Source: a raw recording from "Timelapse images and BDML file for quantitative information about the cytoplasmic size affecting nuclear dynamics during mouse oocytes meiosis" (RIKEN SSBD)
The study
Mouse oocytes with normal, experimentally halved or doubled cytoplasm were followed through meiosis I by 3D confocal time-lapse, to test how cytoplasm size affects the acentrosomal spindle and chromosome alignment.

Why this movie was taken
It is one of several kinetochore recordings from oocytes of different cytoplasmic size. 'EF control' in the file name suggests an electrofusion control with normal cytoplasm volume (inferred); the archive files it under the doubled-cytoplasm experiment. One live oocyte, single panel. Magenta: chromosomes (H2B-mCherry). Green: kinetochores (2mNeonGreen-CENP-C). The spindle is unlabelled and may be seen side-on, tilted or end-on. The field is about 53 µm wide (0.133 µm per pixel), smaller than the cell. 121 frames, 3 min apart, 0 to 360 min from the first frame; it may cover only part of meiosis I, and the time of nuclear envelope breakdown is not recorded. Each frame is a maximum projection of 29 planes 1 µm apart, lightly smoothed, with fixed contrast, so depth is lost. Files were joined and reversed to play forward (order inferred). Whole-field shifts may be microscope re-centring (inferred), not cell movement.

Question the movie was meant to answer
How do the chromosomes and their kinetochores move and become arranged over time during meiosis I in a control oocyte?

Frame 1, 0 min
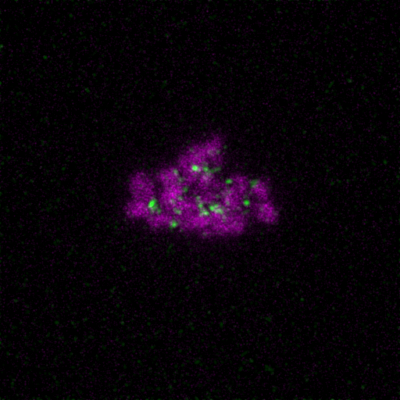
In this mouse oocyte, 20 bivalents (paired homologous chromosomes joined by crossovers) have to be aligned by a spindle built without centrosomes. H2B marks the chromatin. CENP-C marks the kinetochores, which bind microtubules; the two sister kinetochores of each homolog normally act as one unit, so about 40 units are expected. In other mouse oocyte studies, many microtubule-organizing centres first form a ball of microtubules that slowly becomes bipolar, while the chromosomes are pushed to its surface as a belt and then attach to opposite poles over hours. Here, a probable electrofusion control with normal cytoplasm provides the baseline for asking how cell volume changes this process.

The chromosomes are condensed but not aligned. They form an irregular group roughly 20 µm across, with lobes projecting from one side and from both ends and no compact plate. The kinetochores are scattered and partly clustered, many of them toward the interior of the group, without two opposed rows, so there is no sign yet of consistent biorientation. This fits early prometaphase I, probably soon after nuclear envelope breakdown. Interior kinetochores could reflect centromeres facing a central microtubule mass, but the projection and unlabelled spindle leave this, and the spindle axis, undecided.

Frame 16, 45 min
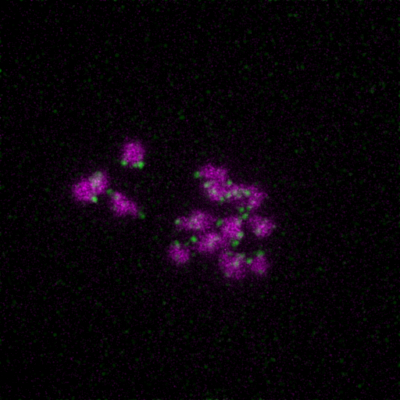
The bivalents are dispersing and being sorted individually, as expected when microtubules grow among them in prometaphase I. Over the first 24 minutes the clump loosens into distinct bodies around small chromatin-poor spaces, with many CENP-C signals facing inward. This strengthens the idea of a central microtubule mass with chromosome arms pushed outward, though the spindle remains unseen. Between 30 and 36 minutes a small group, about four bivalents, separates quickly from the rest and is still apart at 45 minutes, so the set now spans roughly 27 µm.

This is not anaphase: the split is very unequal, and some separated bodies still carry kinetochores in pairs. One has two CENP-C spots on the same side, facing inward, which argues against stable biorientation. A neighbour is elongated with spots at opposite ends, suggesting tension from opposing microtubules. The group was probably carried off by pushing on its arms or by attachment to a separate microtubule-organizing centre. No plate has formed.

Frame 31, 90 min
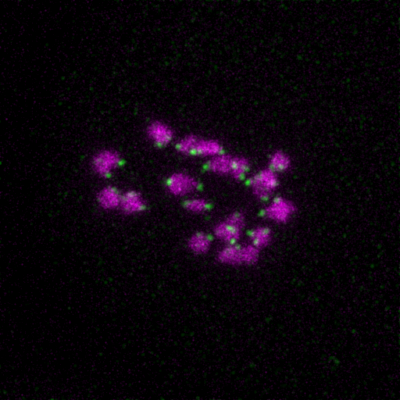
The bivalents have spread around the outside of a shared, largely chromatin-poor space, and some now appear to be under tension from two sides, so the spindle is probably becoming bipolar. Two central bivalents, from about 60 minutes, keep CENP-C signals at opposite ends and lie roughly parallel. Another elongated one nearby is similar, giving a first hint of a common axis along the length of the set. Stretching between opposing microtubules would explain this, though CENP-C alone cannot prove attachment.

Alignment is far from complete. Bivalents at both ends still have kinetochores facing inward, and some show both on that side, which fits arms pushed outward with kinetochores engaged from one side or laterally. Of the four displaced bivalents, one nears the main set between 66 and 84 minutes and now continues its upper edge, while three remain at the end. This weakens the separate-organizing-centre idea: they may instead sit near one pole of a single spindle. The set is longest, about 30 µm, from 57 to 72 minutes and is back to about 28 µm by 90, while its breadth grows from 14 to 16 µm. It has therefore stopped lengthening and begun to widen, still with no plate.

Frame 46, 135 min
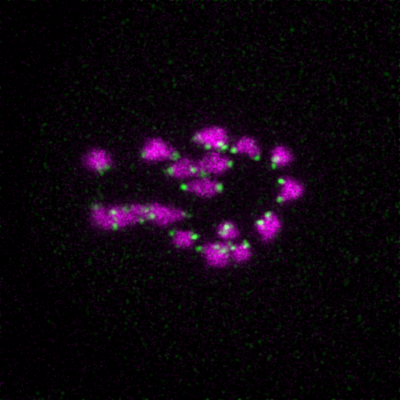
Biorientation is spreading through the set, while bivalents near both ends remain uncongressed, as expected of a spindle becoming bipolar in prometaphase I. By 135 minutes, several bivalents in the middle and along the sides carry CENP-C signals at opposite ends, roughly parallel to the long axis of the set. The clearest has its two signals almost 5 µm apart across stretched chromatin, which suggests opposing pulls. Their shared tilt until about 126 minutes has largely gone by 135, so the spindle may have turned slightly.

Between 105 and 114 minutes, the gap beside the two lower displaced bivalents closes and a file of bivalents connects them to the main set. This supports a single spindle, although projection may exaggerate the contact. The third stays isolated.

At the opposite end, three bivalents form an arc with kinetochores facing inward and arms outward, probably held from one side or laterally. The set shortens to about 27 µm at 111 minutes and returns to about 30 by 135, no longer than it was at an hour, so its length gives no clear sign of spindle elongation. Its breadth does increase, from about 16 to 18-19 µm, so the bivalents are spread over a wider space, still with no plate.

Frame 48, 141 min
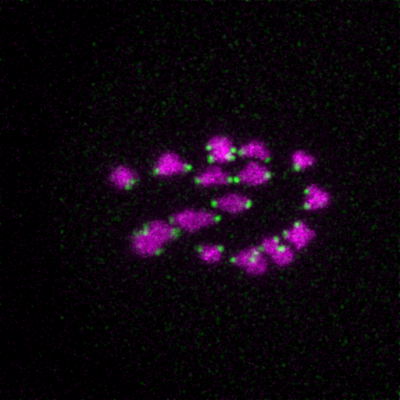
More bivalents now appear bioriented, and those nearer one end are being drawn inward, as in prometaphase congression. A body along the upper side, probably two overlapping bivalents, had most of its CENP-C signals facing inward at 135 minutes and by 141 carries two at each end, so its kinetochores have probably switched to opposing pulls. The file resolves into a stretched bivalent, with signals about 6 µm apart, and a broader outer body that has moved roughly 1.5 µm closer to the central bivalents. Microtubule pulling or kinetochore motors sliding it along neighbouring fibres could do this.

Two central bivalents now lie end to end, their facing kinetochores almost touching. Each may be under tension without sharing an equator, so biorientation is running ahead of alignment. The isolated bivalent and the opposite arc still have inward-facing kinetochores, and the span stays near 30 µm. The shared shift of the whole set is probably re-centring or drift.

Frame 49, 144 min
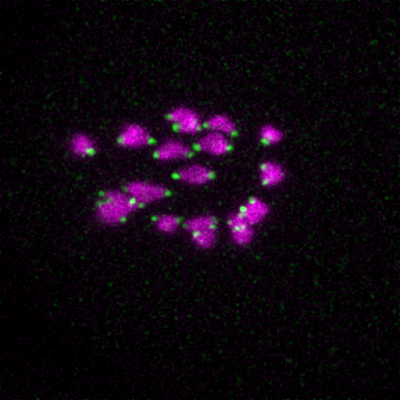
Individual bivalents keep moving independently within a shared spindle, and biorientation is still spreading faster than alignment. After allowing for the roughly 6 µm shift of the whole set, probably re-centring, most bivalents moved about 1 µm or less relative to their neighbours.

The clearest change is in two overlapping bivalents on the lower side. They draw away from the arc, and one now appears to lie along the long axis with CENP-C signals at both ends, probably turned by newly gained opposing attachments. Its partner still projects outward, so overlap leaves some signals uncertain. Nearby, the stretched bivalent slides about 1 µm toward the outer body while staying roughly 5.5 µm long, suggesting shifting forces under continued tension.

The two end-to-end central bivalents are now slightly offset, supporting separate bivalents that happened to meet. The isolated bivalent and the far-end bivalents keep inward-facing kinetochores. The span remains near 29 µm, without a plate.

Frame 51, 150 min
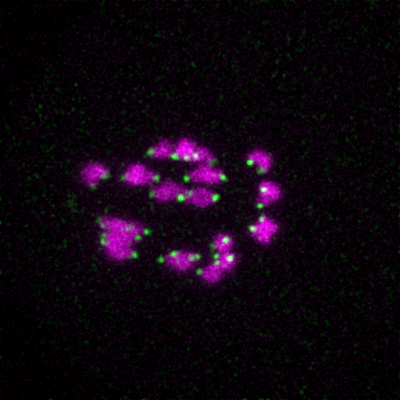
The oocyte is still in prometaphase I, and its bivalents move independently by up to about 3 µm in 6 minutes, so opposing attachments have not yet fixed their positions. The stretched bivalent slides outward until it lies abreast of the broader body. Together they show about three CENP-C signals on each side, consistent with roughly three bivalents bioriented side by side, though projection obscures the pairing. They remain off-centre, so this is local stacking rather than congression.

At the opposite end, the arc splits: one bivalent moves toward the two end bivalents as the rest shift inward, doubling their separation to about 6 µm. All three at this end keep inward-facing kinetochores. Centrally, the earlier end-to-end pair separates and one partner now overlaps a different bivalent, further evidence of independent sliding. One movement does point to a common equator: two bioriented bivalents facing each other in the upper central row close from about 12 to 10 µm apart between 147 and 150 minutes.

The isolated bivalent's two signals have become distinct, perhaps through rotation, but show no clear biorientation. The span shortens slightly, to about 27 µm, with no plate.

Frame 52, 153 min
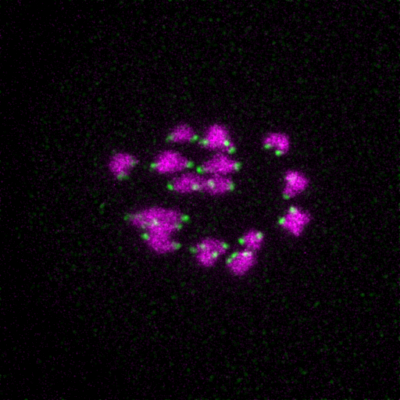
The bioriented bivalents are now converging on a common mid-region while those at the ends stay behind, so congression is becoming coordinated. Once the roughly 4 µm shared shift (probably re-centring) is discounted, central bivalents on both sides slide about 1 µm toward the middle. The two facing each other in the upper central row, already approaching by 150 minutes, close from nearly 10 to about 7.5 µm apart, centre to centre. The lowest bivalent of the off-centre stack slides about 2 µm inward with its CENP-C signals still about 4.5 µm apart, so it probably moves under sustained tension. The stack was therefore transient. Its upper part lengthens on the inner side, perhaps by stretching, though overlapping bivalents could also do this.

The lower arc compacts as one bivalent moves across its neighbour. The isolated bivalent barely moves, and the three at the far end still have kinetochores facing inward; one is horseshoe-shaped with both at its inner tips, arguing against biorientation. The span remains near 27 µm, with no plate.

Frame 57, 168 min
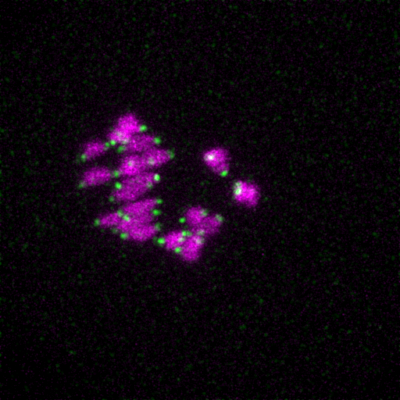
Congression now gathers most bivalents into a forming metaphase plate, the first in this movie. The two files in the middle merge into one packed column with CENP-C signals mostly toward its two faces, and the whole set shortens from about 27 to 24 µm.

Two of the stragglers join. The horseshoe-shaped bivalent slides nearly 3 µm toward its neighbours by 156 minutes and is against them by 159. The long-isolated bivalent still faces inward at 159, but by 162 it is stretched and closer to the column, with signals at both ends. It has probably gained a second, opposing attachment, so the tension and the inward movement begin almost together.

Two bivalents stay behind at the far end, the lower one with both kinetochores facing inward, and the lower arc remains an off-centre cluster with unclear pairing. From 162 minutes the remaining bivalents share a new tilt, fluctuating around 15°, which could mean that the spindle turned slightly as a unit.

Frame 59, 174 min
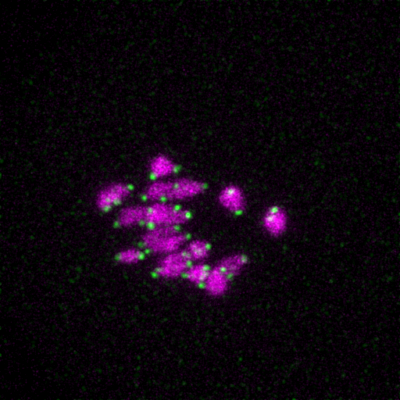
The forming plate is still loose: bivalents keep joining it while others slide partway out, so alignment in this oocyte is dynamic rather than a one-way gathering. One bivalent leaves the lower arc and by 171 minutes stands alone, with CENP-C signals at opposite ends about 3.5 µm apart. By 174 it has slid roughly 2.5 µm to the column's edge, consistent with congression under opposing pulls. The nearer straggler also closes in, its gap to the column falling from about 4 to 2 µm, partly because the facing row reaches outward. Its signals lie largely across the spindle axis, so it may be moving before full biorientation.

On the opposite side, a small bivalent slides out about 1 µm with signals still at both ends, probably oscillating under tension. Another seems to join the upper outlier there, though overlap obscures this. The farthest bivalent turns but keeps both kinetochores on one side. The shared tilt eases only slightly in the central rows, to roughly 10°, too small a change to separate spindle rocking from local movement. The span stays near 25 µm.

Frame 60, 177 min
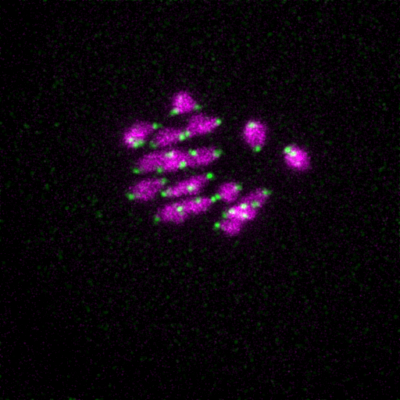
The bivalents still have no stable common equator: over these 3 minutes the forming plate loosens, as neighbours slide past each other along the spindle axis while apparently staying bioriented. After a shared shift of roughly 8 µm is discounted as probable re-centring, the overlapping pair in the upper row draws apart and now lies end to end, with facing CENP-C signals almost touching. Two lower bivalents also become staggered, and a small one slides about 1 µm toward the stragglers. Unequal, shifting pulls on individual bivalents could explain this.

The lower arc changes differently: another bivalent seems to join it, and the group narrows and lies closer to the shared axis, suggesting better biorientation, although overlap hides the pairing.

The nearer straggler's gap widens to about 3 µm, mostly because the facing row retreats. The farthest bivalent still has both kinetochores facing inward. The central rows tilt about 6° further, to nearly 20°. The stragglers do not swing with them, so local realignment is possible, but a small turn of the spindle cannot be excluded.

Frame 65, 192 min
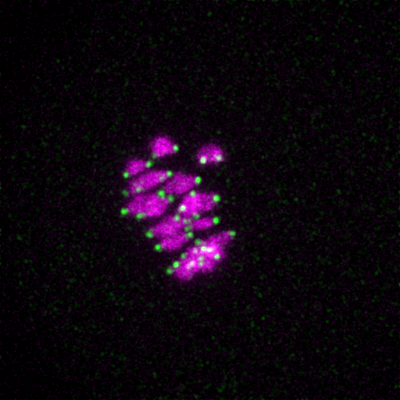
Congression now brings in both far-end stragglers, so the set shortens from about 25 to 15 µm along the spindle axis. Individual bivalents stay stretched, so spindle tilt alone does not explain the shortening. The farthest bivalent moves about 5 µm inward relative to its neighbour between 180 and 183 minutes, with both CENP-C signals leading, and merges with the lower rows by 186. It was probably pulled in or carried along neighbouring fibres before biorienting. The nearer straggler meets the facing row by 186. By 192 this paired body carries signals at both ends, suggesting it has turned to face both poles.

One bivalent does the reverse. It apparently leaves the opposite upper outlier after 183, crosses the column's edge at roughly 1 µm/min and overshoots to the other side, its two signals still facing the column. Its former partner stays behind, apparently bioriented. Weak or one-sided attachment could allow such a crossing. The plate is still about two staggered bivalents deep.

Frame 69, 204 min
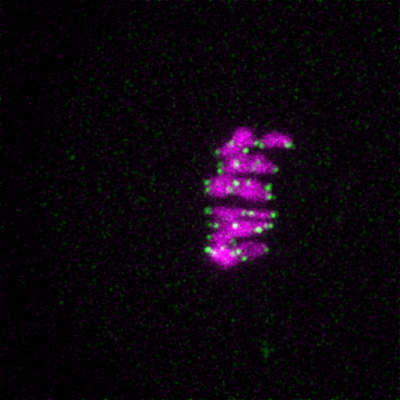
The plate is tightening: staggered, bioriented bivalents slide into register, so neighbours that lay end to end now increasingly overlap side by side. Along the spindle axis, the main column shortens from about 13 to 10 µm while its width across that axis stays near 19 µm. More CENP-C signals line its two faces, although those still in the middle show that alignment is incomplete. The column turns by roughly 30° and its bivalents the same way by about 20°, which fits rotation of the spindle or the whole oocyte, with sliding into register adding to the column's turn.

The bivalent that overshot behaves differently. It swings repeatedly toward and away from the uppermost bivalent, by about 2.5-4 µm per 3 minutes, as expected of unstable attachment. Both its kinetochores face the column at first; it turns by 201, and at 204 it is elongated along the axis with signals about 3.6 µm apart. It has probably just gained opposing attachments, but it remains outside the plate. The lower cluster also stays crowded and uneven.

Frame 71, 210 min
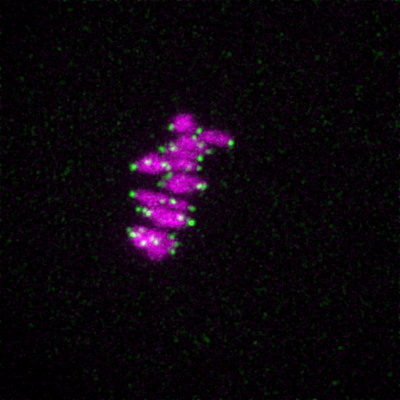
The oocyte is still refining its plate: bivalents keep sliding and rearranging, and the last outlier is only now making contact with the column. After discounting a shared shift of nearly 8 µm (probable re-centring), the outlier's inner end meets the column just below the uppermost bivalent by 207 minutes and stays there. It remains stretched along the axis with CENP-C signals at both ends, supporting biorientation, but still projects about 4 µm to one side, so contact has come before alignment.

The lower cluster shortens along the axis from nearly 8 to about 6 µm, and three signals now line one of its faces, suggesting better congression. Two bivalents that shared a central row instead slide past each other, leaving one displaced toward the opposite pole, so the plate remains staggered. One lower row lengthens at 207 then overlaps again by 210, consistent with oscillation under tension. Column and rows turn together by about 10°, so the spindle or oocyte probably rotates.

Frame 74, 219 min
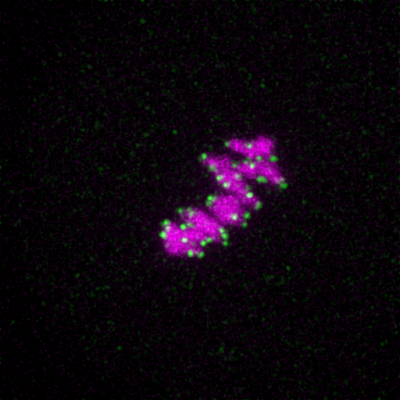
The oocyte is bringing its last clear outlier into the plate, but alignment is now uneven: the lower half is well ordered while the upper half still shifts. By 213 minutes the outlier's outer kinetochore lies nearly level with the neighbouring row, and by 219 it lines up with others along that face, so contact has progressed to congression under probable opposing pulls. The gap above the lower cluster also closes by 213. By 216, many CENP-C signals line both faces of the lower half, supporting widespread biorientation, although overlap still hides some pairs.

In the upper half, two bivalents probably lie end to end, giving a row nearly 10 µm long with interior kinetochores. The top body lengthens to about 6 µm between 216 and 219, either by stretching or by a hidden neighbour sliding out.

The column turns by about 20° and its rows the same way by somewhat less, continuing the earlier rotation of the spindle or oocyte. Homologs have not separated.

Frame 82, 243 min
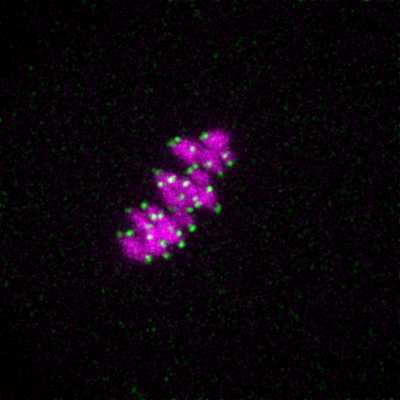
The oocyte has now gathered all its bivalents into one plate, and the uneven upper half catches up, but bioriented bivalents still slide back and forth within it. The nearly 10 µm row shortens to about 6 µm by 222 minutes, with CENP-C signals on both faces, as its end-to-end bivalents apparently slide side by side. The top pair still spans about 11 µm at 222 and shortens to about 8 µm by 231, when the plate is its straightest and most compact so far.

Order then partly loosens. A top bivalent slides out about 2 µm by 240 and is drawn back by 243, as expected of oscillation under opposing pulls. From 234, gaps divide the plate into three groups. These gaps run between neighbouring bivalents, along the spindle axis, so they are not homolog separation. Interior signals at 243 suggest renewed stagger, or a tilted plate.

The column swings back by about 15° by 228, then more than 20° the other way by 237, past its starting angle, and back again by about 13° at 243. The rows follow the later swing, so the spindle or oocyte is probably rocking rather than turning steadily one way.

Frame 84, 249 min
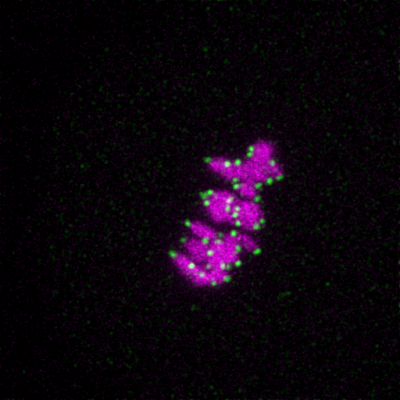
The oocyte holds its loose plate, with bioriented bivalents still shifting along the spindle axis and no sign of homolog separation. In the central group, the overlapping bivalents sort into two bodies lying end to end by 249 minutes. CENP-C signals line both the outer end and the inner end of each body. If homologs were parting, kinetochores should instead lead each half outward, so the cleft most likely lies between whole bivalents that remain joined. This favours stagger over plate tilt for the interior signals at 243.

At both ends of the plate, a bivalent tapers toward the same pole with one kinetochore at its tip. In the upper row, that kinetochore ends up about 2.5-3 µm beyond its nearest neighbour, after starting almost beside it, and the row lengthens from about 8 to 10 µm. Stronger or one-sided pulling on single bivalents would explain this.

The plate stays about 21 µm wide and turns slightly with its rows, probably as the spindle rocks. The roughly 7 µm shared shift is probably re-centring.

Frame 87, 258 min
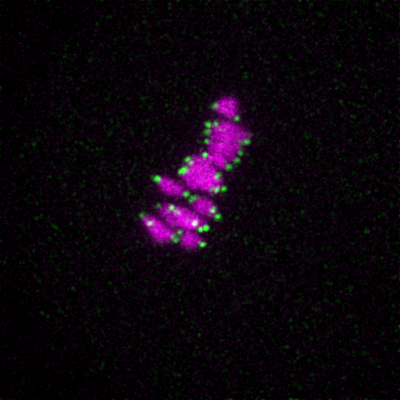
The oocyte's plate reverses its pattern of order: the upper and central bivalents come into register, while the lower ones sort into staggered pairs without separating their homologs. The tapered bivalent in the upper row is drawn back by 252 minutes, and the upper group narrows to about 5-6 µm along the spindle axis, with CENP-C signals lining its two faces. The central end-to-end bivalents overlap from 252 and lose most interior signals by 258, consistent with both sliding to a shared equator under opposing pulls.

In the lower half, two pairs now lie end to end, each 9-10 µm long, with CENP-C at both ends of each body. Whole, bioriented bivalents therefore sit on either side of the equator. The lowest pair was already end to end at 252, overlapped at 255 and parted again at 258, which suggests oscillation. At the top, one bivalent becomes separated from its neighbours but keeps two opposed kinetochores, so that gap too lies between bivalents.

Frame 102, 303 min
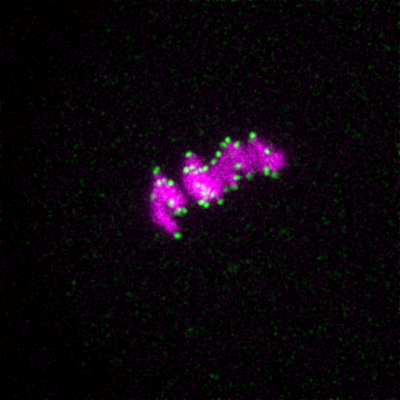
The oocyte tightens most of its plate over these 45 minutes and still keeps its homologs joined, which fits late prometaphase to metaphase I. The lower end-to-end bivalents remain staggered until about 273 minutes, their row reaching roughly 11 µm. They then crowd together by 282, probably sliding past each other under opposing pulls. A similar stagger among the upper bivalents, clear at 282, shortens by 294. At 297-300 the plate is as narrow as at any time so far, about 8 µm overall, and few CENP-C signals lie in its interior. By 303 they line both faces of the upper half, only 5-6 µm apart, though interior signals persist lower down.

Alignment remains reversible. The lowest body, probably two overlapping bivalents, stands apart at 279-288 and rejoins its neighbours by 294. One bivalent there then slides out, and by 303 its leading kinetochore lies about 3 µm beyond theirs. The new gap beside this group again runs between bivalents, so it is not anaphase.

Rows and plate turn the same way, by roughly 30° and 35°, and the plate turns fastest between 291 and 300 minutes. The similar angles fit rotation of the spindle or oocyte.

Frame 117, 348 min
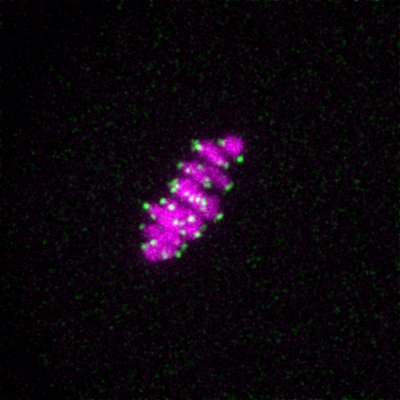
The oocyte gains and loses register more than once in these 45 minutes, so alignment is still dynamic even this late, and the homologs stay joined. The lowest group closes its gap with the neighbours but projects again toward one pole at 318 minutes, when many other CENP-C signals also lie in the plate's interior. By 324 the group is back in line, few interior signals remain, and the plate is straight, with rows about 6 µm deep along the spindle axis. From 330, and clearly at 333-339, many bivalents slide apart into two staggered files, widening the rows to roughly 8-9 µm with many interior signals. This is not lasting homolog separation: by 342-345 most rows have shortened to about 6-7 µm.

Because many bivalents shift together, a common cause such as spindle-wide force changes or tilt is possible, alongside individual oscillation. At 348, interior signals mark renewed stagger in the middle, while the lowest group is compact. A small bivalent near the top, displaced toward one pole at 333-342, moves only partway back: its offset from its neighbour along the spindle axis falls from about 3 to 2 µm. Rows and plate turn together by roughly 30°, with some rocking, again fitting spindle or oocyte rotation.

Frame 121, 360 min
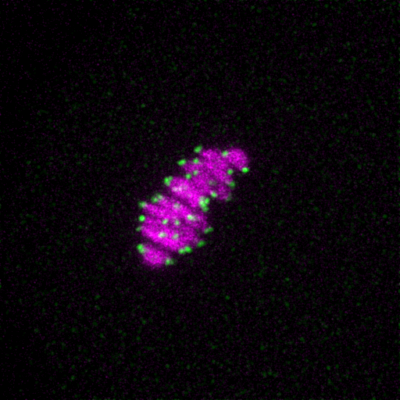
The oocyte still holds its homologs together as the recording ends, with bioriented bivalents sliding within a loose plate. The end-to-end pair in the central row slide apart and sort out: by 354 minutes the two are clearly offset, and by 357 one has apparently packed in with the lower group. That leaves a row about 6 µm long with CENP-C signals at both ends, down from about 7.5 µm. Register is lost elsewhere, as interior signals multiply in the lower group, now up to 8-9 µm deep. Below it, one bivalent stands slightly apart at 360, its kinetochores still opposed about 4 µm apart, so this gap too lies between bivalents. The upper bivalents close their gaps, but the small top one stays displaced toward one pole.

No anaphase occurs in these six hours, so the movie covers only prometaphase into metaphase I. In this probable control, biorientation came before congression, and alignment stayed dynamic. If filming began soon after nuclear envelope breakdown, this is unsurprising: in other mouse oocytes, checkpoint protein leaves the kinetochores gradually from about 3 to 7 hours after breakdown, until anaphase (PMC5665484). A normal-cytoplasm control in this dataset also keeps its homologs joined for nearly 7 hours after its visible breakdown.

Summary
This oocyte must biorient and align about 20 bivalents on a spindle built without centrosomes. At 0 min they form an irregular cluster with scattered CENP-C signals, as in early prometaphase I. By 45 min they have loosened around a chromatin-poor space with many kinetochores facing inward, probably pushed outward by a central microtubule mass, and about four break away at 30-36 min. The set is about 30 µm long by 60 min and then widens rather than lengthens. From 60 min, a few central bivalents keep kinetochores at opposite ends. By 144 min many are bioriented along a shared axis, yet spread over about 29 µm.

Central bivalents begin to converge at 147-150 min, congression is coordinated by 153, and a loose plate has formed by 168. Stragglers join by 192, as the set shortens from about 25 to 15 µm, and the last clear outlier aligns by 219. The plate is narrowest, about 8 µm, at 231, 297-309 and 324 min, and repeatedly loses and regains register between these times and until 360 min. The homologs never separate, so the movie ends in late prometaphase or metaphase I.

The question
In this probable control, most bivalents first disperse, then biorient, then congress to a common plate, where they keep sliding. The clearest frames are 45 min (inward-facing kinetochores), 144 min (bioriented but unaligned bivalents), 168-192 min (plate formation), 231, 309 and 324 min (tightest alignment) and 333-345 min (register lost and largely regained).

Two normal-cytoplasm controls from the same dataset also spread around clear spaces, form stretched parallel bivalents that stay staggered, and keep their homologs joined to the end of their recordings. The loose plate here is therefore not obviously abnormal.

The movie answers the question partly. It shows the sequence well in one oocyte, but projection hides depth and some kinetochore pairs, the spindle and its attachments are unlabelled, and neither nuclear envelope breakdown nor anaphase is timed or seen. The effect of cytoplasmic size cannot be judged without the matched recordings of doubled cytoplasm.

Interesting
1. Bioriented bivalents lie end to end away from a shared equator (141-177 min). Opposing attachment may therefore not be enough for alignment. I am fairly confident of the arrangement, less so of the cause. Tracking kinetochore pairs in 3D with labelled microtubules and poles, then inhibiting CENP-E or chromokinesins, would test it.

2. A straggler moves about 5 µm inward between 180 and 183 min with both kinetochores leading, before visible biorientation. This could be motor transport along neighbouring fibres or one-sided pulling. The orientation is reasonably clear; the mechanism is a guess. Faster imaging with labelled microtubules, with CENP-E or dynein inhibited, could separate them.

3. Many bivalents lose register together and recover within about 6-12 minutes, at 318-324 and again at 333-345 min. A spindle-wide force change is possible, but tilt could mimic it. Confidence is low. Measuring each bivalent's distance to both labelled poles in 3D, in several oocytes, would decide.

